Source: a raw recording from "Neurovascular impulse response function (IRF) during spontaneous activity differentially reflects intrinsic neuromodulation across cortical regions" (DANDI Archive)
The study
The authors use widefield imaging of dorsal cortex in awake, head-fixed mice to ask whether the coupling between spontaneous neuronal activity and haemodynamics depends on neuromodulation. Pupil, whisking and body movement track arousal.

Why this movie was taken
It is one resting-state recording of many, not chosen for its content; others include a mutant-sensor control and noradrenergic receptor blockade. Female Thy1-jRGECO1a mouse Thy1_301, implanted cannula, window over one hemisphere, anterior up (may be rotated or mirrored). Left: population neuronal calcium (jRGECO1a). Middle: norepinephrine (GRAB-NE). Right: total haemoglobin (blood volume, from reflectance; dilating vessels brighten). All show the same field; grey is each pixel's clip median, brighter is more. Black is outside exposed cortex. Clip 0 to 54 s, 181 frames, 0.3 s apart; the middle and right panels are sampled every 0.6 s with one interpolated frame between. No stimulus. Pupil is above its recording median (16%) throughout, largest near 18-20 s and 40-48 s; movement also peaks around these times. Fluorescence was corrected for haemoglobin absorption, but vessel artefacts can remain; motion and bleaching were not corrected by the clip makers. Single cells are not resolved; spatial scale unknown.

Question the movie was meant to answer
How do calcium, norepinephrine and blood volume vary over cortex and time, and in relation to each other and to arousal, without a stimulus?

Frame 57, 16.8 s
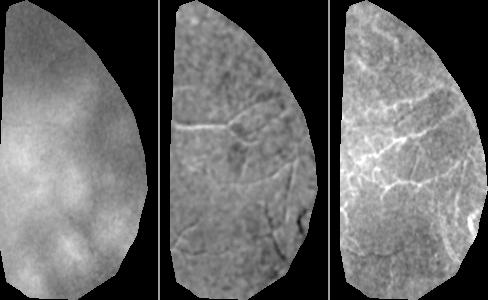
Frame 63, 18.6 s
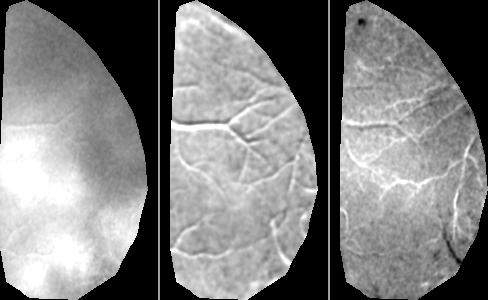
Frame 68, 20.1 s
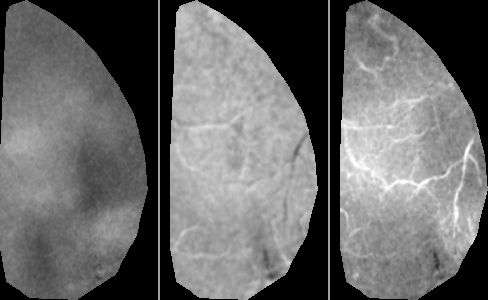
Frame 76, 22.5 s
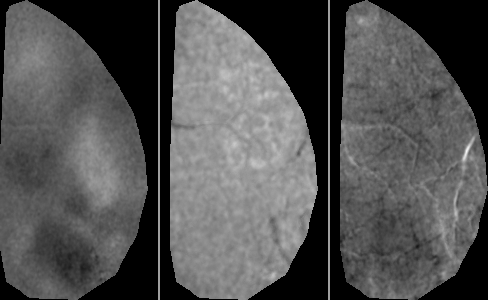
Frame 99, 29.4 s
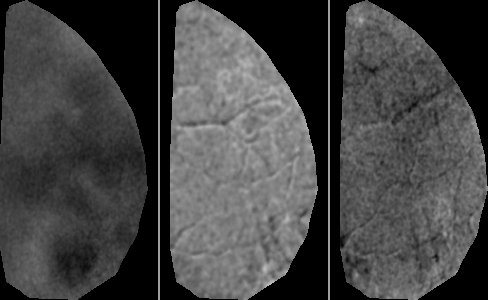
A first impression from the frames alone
A small cortical hub is active through both arousal bouts, then becomes a focal calcium trough. Seen: one compact patch stands out at 16.8 and 19.8 s, and again at 38.4, 39.3, 39.9, 41.4, 43.2, 44.7 and 45.6 s while neighbouring patterns change. A focus is already there at 36.9 s, just before the 37.2 s burst. At or just behind this place a small patch is darker than its surroundings at 22.5-23.1 s and again at 47.1-49.2 s and 52.2 s, after each bout. The notes describe collapse region by region but not this local swing. Inference: prolonged firing may leave afterhyperpolarisation, synaptic depression or lasting local inhibition, or an input may be withdrawn from this area specifically. The area may be a trunk/limb somatosensory, parietal or anterior higher visual area. Caution: dark tissue nearby at 4.5-6.0 s was not preceded by a comparable bout, and the troughs sit slightly behind the hot spot.

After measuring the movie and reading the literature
Dark patch after arousal is mainly resting level
After two bouts of arousal in one mouse, a small cortical patch looked dark mainly because it was back at its resting level while cortex beside it was still raised, and the dip was not seen to repeat at that place in other recordings.

Two tests this idea most needs could not be run: averaging many bout offsets, and identifying the area. A third, repetition, came out negative as far as it goes: 0 of 4 other movies show the swing at this place, though none has a comparable bout at a well-registered site.

In the main clip a compact patch at the lateral edge of active mid-cortex is bright through both arousal bouts. Its position is steady, but it is one of ten local peaks shared by the bouts and only third by contrast, so 'hub' is too strong.

Afterwards a small dark place does appear. It lies about 15 px behind the bright centre. The bright centre is darker than its ring after one bout of two (-0.06, -0.60), the posterior site after both (-0.48, -0.84). The posterior dip exceeds what quiet windows give anywhere in the field and survives changes of patch size and baseline. The two sites covary strongly and may be one domain or two neighbours.

The dip is relative. At the posterior site absolute calcium is +0.54% above quiet after bout 1 and -0.03% after bout 2, and 0 of 26 post-bout frames fall below the quiet 5th percentile, while 16 of 26 do so in contrast. Lateral cortex is meanwhile 1.8-1.9% up. The patch is thus mostly at rest inside a raised neighbourhood. There is also a smaller local share, since it is below its medial side after bout 2 and its anterior side after bout 1.

I first thought the patch dropped sooner than neighbours. That is wrong: its half-fall times match those of four other bout sites. What differs is the level reached.

Afterhyperpolarisation or synaptic depression is not needed, although suppression hidden under raised drive remains possible. A blood artefact is not fully excluded: local haemoglobin is slightly above its quiet value after the bouts. But it is about the same during bout 2, when calcium contrast has the opposite sign.

The cause is untested. Contrast at the posterior site follows movement better than pupil in this clip (partial r 0.72 and -0.22), which fits loss of movement-related drive, but the same mouse's other rest clip shows no such relation.

The source abstract does not mention this; the paper was not found. The nearest paper opened, PMC11136495, already aligns regionally uneven cortical activity with behaviour and arousal. What remains is a description of one patch after two bouts, of low interest unless full recordings repeat it.

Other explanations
(1) Afterhyperpolarisation, depression or lasting local inhibition (0.1). For: after 2 of 2 bouts; deeper after the longer one (-0.48, -0.84). Against: 0 of 26 post frames below the quiet 5th percentile; hot centre has no mean contrast trough after bout 1; the site that was brightest in bout 2 is not the deepest. Suppression that only cancels raised drive is not excluded, and whether depth scales with activity cannot be tested with two bouts. (2) Vessel or haemoglobin-correction residue (0.1). For: branch vessel near the site; hot-site Ca-Hb r 0.70 at +0.9 s; at the trough site local Hb is 0.14-0.20 uM above its quiet value after the bouts, the direction in which under-correction would darken calcium, and Ca-Hb r reaches -0.27 at negative lag. Against: local Hb is about equal in bout 2 (0.11) and after it (0.08) while calcium contrast goes +0.62 to -0.85; shape is a blob, not a vessel. (3) Ordinary mosaic fluctuation chosen by eye (0.15). For: 2 bouts; single-window lows of -0.55 to -0.7 in quiet; a -1.09 dark patch elsewhere at 6.0 s; no repeat in other clips. Against: quiet-window comparison. (4) Two adjoining areas, one hot and one cold: centres 15 px apart, strongly covarying; not excluded, overlaps with the best explanation.

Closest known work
Nearest that I opened: PMC11136495 (keyword passages only), pan-cortical two-photon imaging aligned to walking, whisking and arousal, with behaviour-aligned ensembles spread unevenly over areas. Same: spontaneous behaviour and regionally uneven cortical activity. Differs: passages read give no calcium level after bouts. Left as new: only a description of one patch after two bouts. Also opened: PMC12436497, RL, S1 trunk and barrel cortex in one field, relevant to which area this may be, but sensory mapping and development; PMC11177117, a similar jRGECO1a/GRAB widefield method with haemodynamic correction, no bout offsets. Abstract only, not opened: PMC8967903 (sign of running-activity correlation differs by visual area, negative in anterior extrastriate cortex) and PMC10238096 (cholinergic and noradrenergic axons follow pupil and movement). None found with the same swing; search was limited to open titles and abstracts.

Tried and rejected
Earlier decay of the patch: tested and rejected. Circular-shift null (p 0.14 hot, 0 of 161 shifts as low at trough): not relied on with two bouts. Fit on quiet frames within-clip (past local activity to next contrast r +0.34 hot, -0.21 trough; 39 overlapping windows): inconclusive. Could excerpting or processing make it? Median subtraction removes one constant per pixel, so cannot create differences between times, but grey means 'clip median', not rest, and makes a return to rest look dark. Contrast depends on the surround by construction. The clip holds two bouts picked by chance from a 10-minute recording. Scatter and 1 px smoothing blur borders. Bleaching over 54 s: the swing reverses within the clip and survives pre-bout or mid-clip baselines. Motion not separately corrected. A check numbers for rec_16137879 were wrong (8-bit overflow) and replaced by a check.

